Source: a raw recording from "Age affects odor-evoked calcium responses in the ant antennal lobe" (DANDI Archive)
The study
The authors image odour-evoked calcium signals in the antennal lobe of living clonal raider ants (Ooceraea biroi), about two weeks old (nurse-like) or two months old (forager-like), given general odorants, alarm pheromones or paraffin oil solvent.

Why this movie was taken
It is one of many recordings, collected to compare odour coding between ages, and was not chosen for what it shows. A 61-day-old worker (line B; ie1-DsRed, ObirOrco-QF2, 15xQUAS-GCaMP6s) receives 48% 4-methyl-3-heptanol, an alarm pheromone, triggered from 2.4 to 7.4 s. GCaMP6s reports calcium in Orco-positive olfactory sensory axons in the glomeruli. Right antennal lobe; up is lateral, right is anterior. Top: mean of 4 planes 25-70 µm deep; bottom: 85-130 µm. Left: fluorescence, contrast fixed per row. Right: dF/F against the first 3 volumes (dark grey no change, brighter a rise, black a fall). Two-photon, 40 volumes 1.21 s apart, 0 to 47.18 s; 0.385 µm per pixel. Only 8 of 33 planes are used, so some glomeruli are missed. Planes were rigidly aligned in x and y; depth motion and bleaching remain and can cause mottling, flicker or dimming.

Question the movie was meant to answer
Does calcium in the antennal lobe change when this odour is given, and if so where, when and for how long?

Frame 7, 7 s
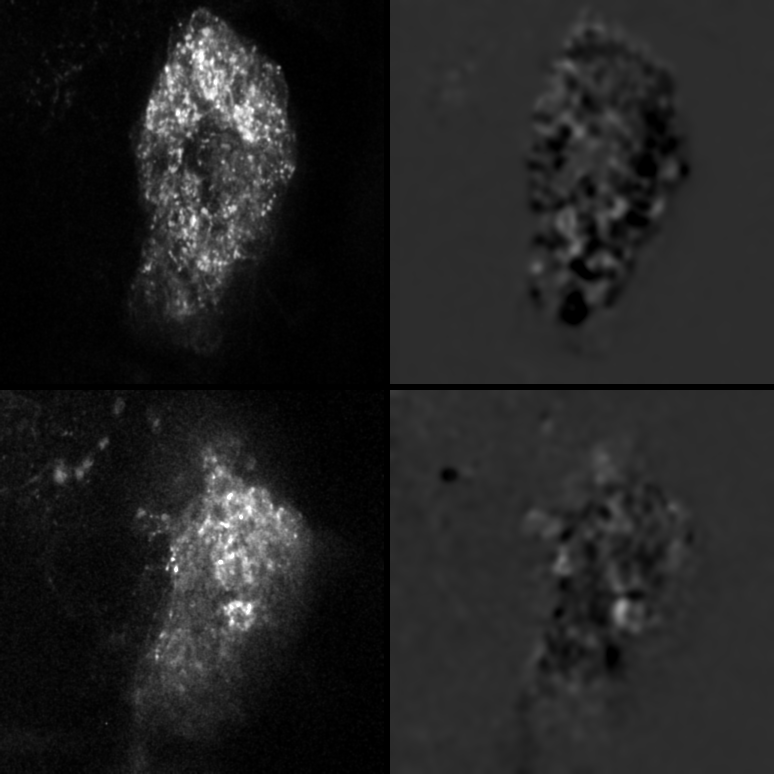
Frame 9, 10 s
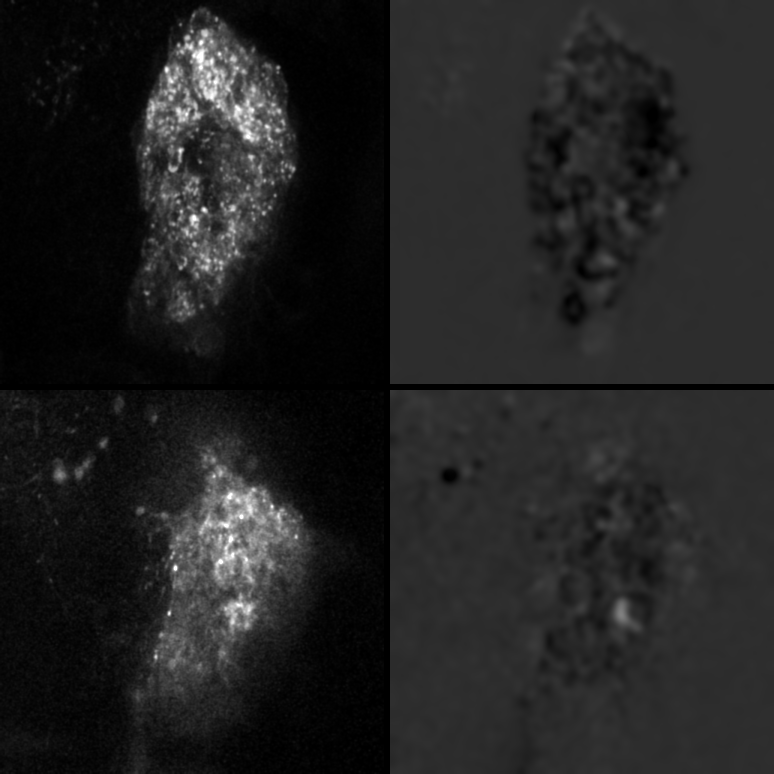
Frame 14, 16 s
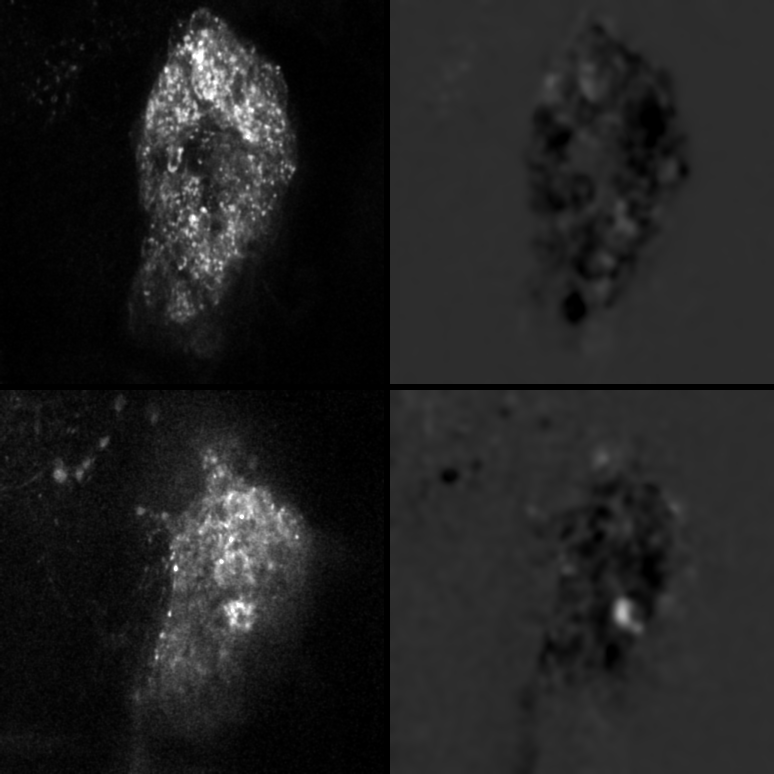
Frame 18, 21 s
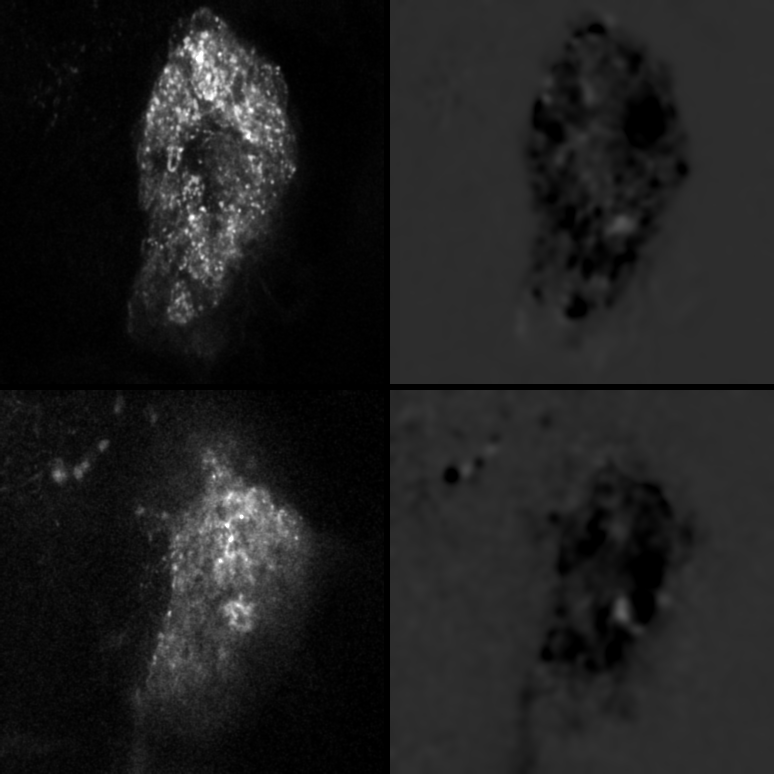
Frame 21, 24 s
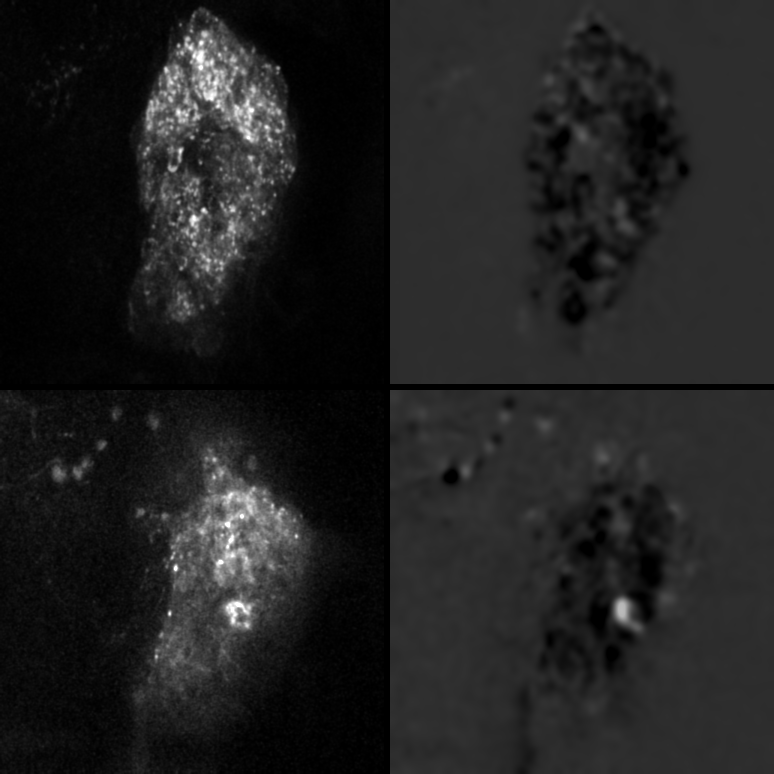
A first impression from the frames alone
Presynaptic calcium in one alarm-pheromone glomerulus outlasts a 5 s pulse by about 40 s. Frames: the glomerulus brightens at 7 s, is strongest at about 16 to 27 s, long after the valve closed at 7.4 s, and is still above baseline at 47 s while its neighbours dim. Established: GCaMP6s alone decays within seconds, so the indicator does not explain the tail. Inference: prolonged firing, odour held in the sensilla or calcium release from stores keeps the terminals loaded, which could let a brief alarm signal outlast its source. A lasting offset in depth could contribute, because the onset coincides with movement.

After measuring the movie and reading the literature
Alarm-odour calcium signal lingers after the puff ends
In three of four recordings, from two of three ants, one small cluster of smell-nerve endings brightened after a five-second puff of alarm odour and stayed brighter than its surroundings for about half a minute after the valve closed, but odour that lingers could be the cause.

Ant alarm odours act briefly, so a nerve signal that outlives the puff would matter. The first reader saw one deep glomerulus brighten at 7 s and stay bright to 47 s.

First, what is missing or went against it. No solvent trial, calcium-independent label or odour measurement was available, so the cause is untested. In the main movie the last 6 s are not secure: after depth correction the glomerulus is at 1.10, and 3-5 of 40 control discs match it. The same correction leaves a 14% deficit at this site in the isopropanol movie, as large as that late excess. Raw whole-disc fluorescence ends below baseline (0.89), and the right half shows no late excess.

What survives is narrower. From 7 to about 40 s no control disc of 40 matches the glomerulus (depth-corrected 1.20, 1.27, 1.26, 1.14), whichever isopropanol frames serve as reference. The surround-normalised signal peaks at 18 s and halves by 38.7 s. The volume moves at onset, but this ant's second trial, with no such movement, shows the same ring more strongly (1.65 at peak, 1.31 at the end; 0 of 40 controls throughout). Another old ant shows a similarly placed crescent above all 40 controls to about 40 s, though uncorrected for depth, and 4 of 40 match it at the end. The third ant is not convincing. Thus 3 of 4 alarm-odour movies, from 2 of 3 ants, carry the claim to about 40 s. The one isopropanol movie from the first ant shows no rise; old ants are reported to respond little to isopropanol, so it controls for airflow and drift, not odour class.

The display could contribute: the deep panel averages four planes 15 um apart, so one disc may mix glomeruli, and depth shift may shape the one-sided crescent. Averaging and baseline choice would not produce the matched rise in the second trial and its absence with isopropanol.

The mechanism is inferred. The signal climbs for many seconds after valve closure, which fits slow clearance of a concentrated alcohol; sustained firing or calcium stores remain possible. Indicator decay alone is unlikely.

The source paper averages its peak after the valve closes and integrates to frame 40; its Figure 3 captions describe such time series, so the tail is probably plotted, but its duration for this odour is not discussed in the text read. Prolonged calcium in olfactory sensory axons is known in flies, as is prolonged activity at high concentration. This is a repeatable signal of a known kind with a probably ordinary cause. A photoionisation trace at the antenna with sensillum recordings would decide.

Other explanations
1) Depth shift plus bleaching makes the whole signal: about 5%; but it could make the 41-47 s portion in the main movie (about 45%). For: movement at onset, landmark cell dims to about 0.75, excess confined to one half, and a 14% error at this site with isopropanol. Against: no control disc matches frames 7-34, result is independent of which isopropanol frames are used, and the second trial has no movement dip.
2) Sustained firing after the odour has gone: about 20%; known in flies, untested here.
3) Calcium stores or slow clearance in the terminal: about 10%; untested.
4) GCaMP6s decay alone: about 5%. The signal rises for 10 s or more after closure; a young ant's broad ethanol response halves by 18 s, but that is another ant, age and odour, not bleach-corrected.
5) Airflow: unlikely; isopropanol through the same olfactometer gives no rise. A solvent trial is the proper test and was not available.

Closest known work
Nearest: PMC11265976 (opened), same data, odour and glomerulus class; it measures amplitude and area. Left as new is only a stated duration for this odour (half-fall 31-39 s after valve closure in three movies), which its Fig 3 may already show. PMC5960692 (opened at passages): fly sensory axons in the antennal lobe show calcium outlasting a 10 s odour; same compartment and kind of signal, different insect and odours. PMC4994068 (opened at passages): high odour concentrations prolong fly sensory-neuron activity, and the authors leave open lingering odour versus intracellular cascades; voltage imaging, differing time scale. PMC9941220 (opened at passages): attraction of these ants to this odour persists beyond the first minute with the source still present. The earlier 90-day-old ant study (reference 18) was not reachable under the id tried.

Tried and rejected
Whole-disc raw trace alone: bleaching and drift take it to 0.89. "Above baseline at 47 s" in the main movie: narrowed, since 3-5 of 40 controls match it after correction. Worry that late isopropanol frames, in which the disc falls, inflated the correction: tested with early-only bases, values barely change. Residual xy shift: within 0.4 px. rec_16037134 as a repeat: rejected; site A (1.12, 1.09, 1.06, 0.98) is matched by up to 16 of 40 controls; site B (about 1.25, no decay) beats all but 0-1 of 40 but lies in a movie with strong depth motion. Second sites: in rec_16048057 site B is within controls (8-23 of 40 match) and in rec_16037200 site B is matched by 0-10 of 40, so neither is claimed. Bright patch at the top of the deep lobe not counted; probably depth (inference). Isopropanol disc has brief spikes near 29 and 39 s. Depth correction was not run for other ants, which lack a same-ant control movie.

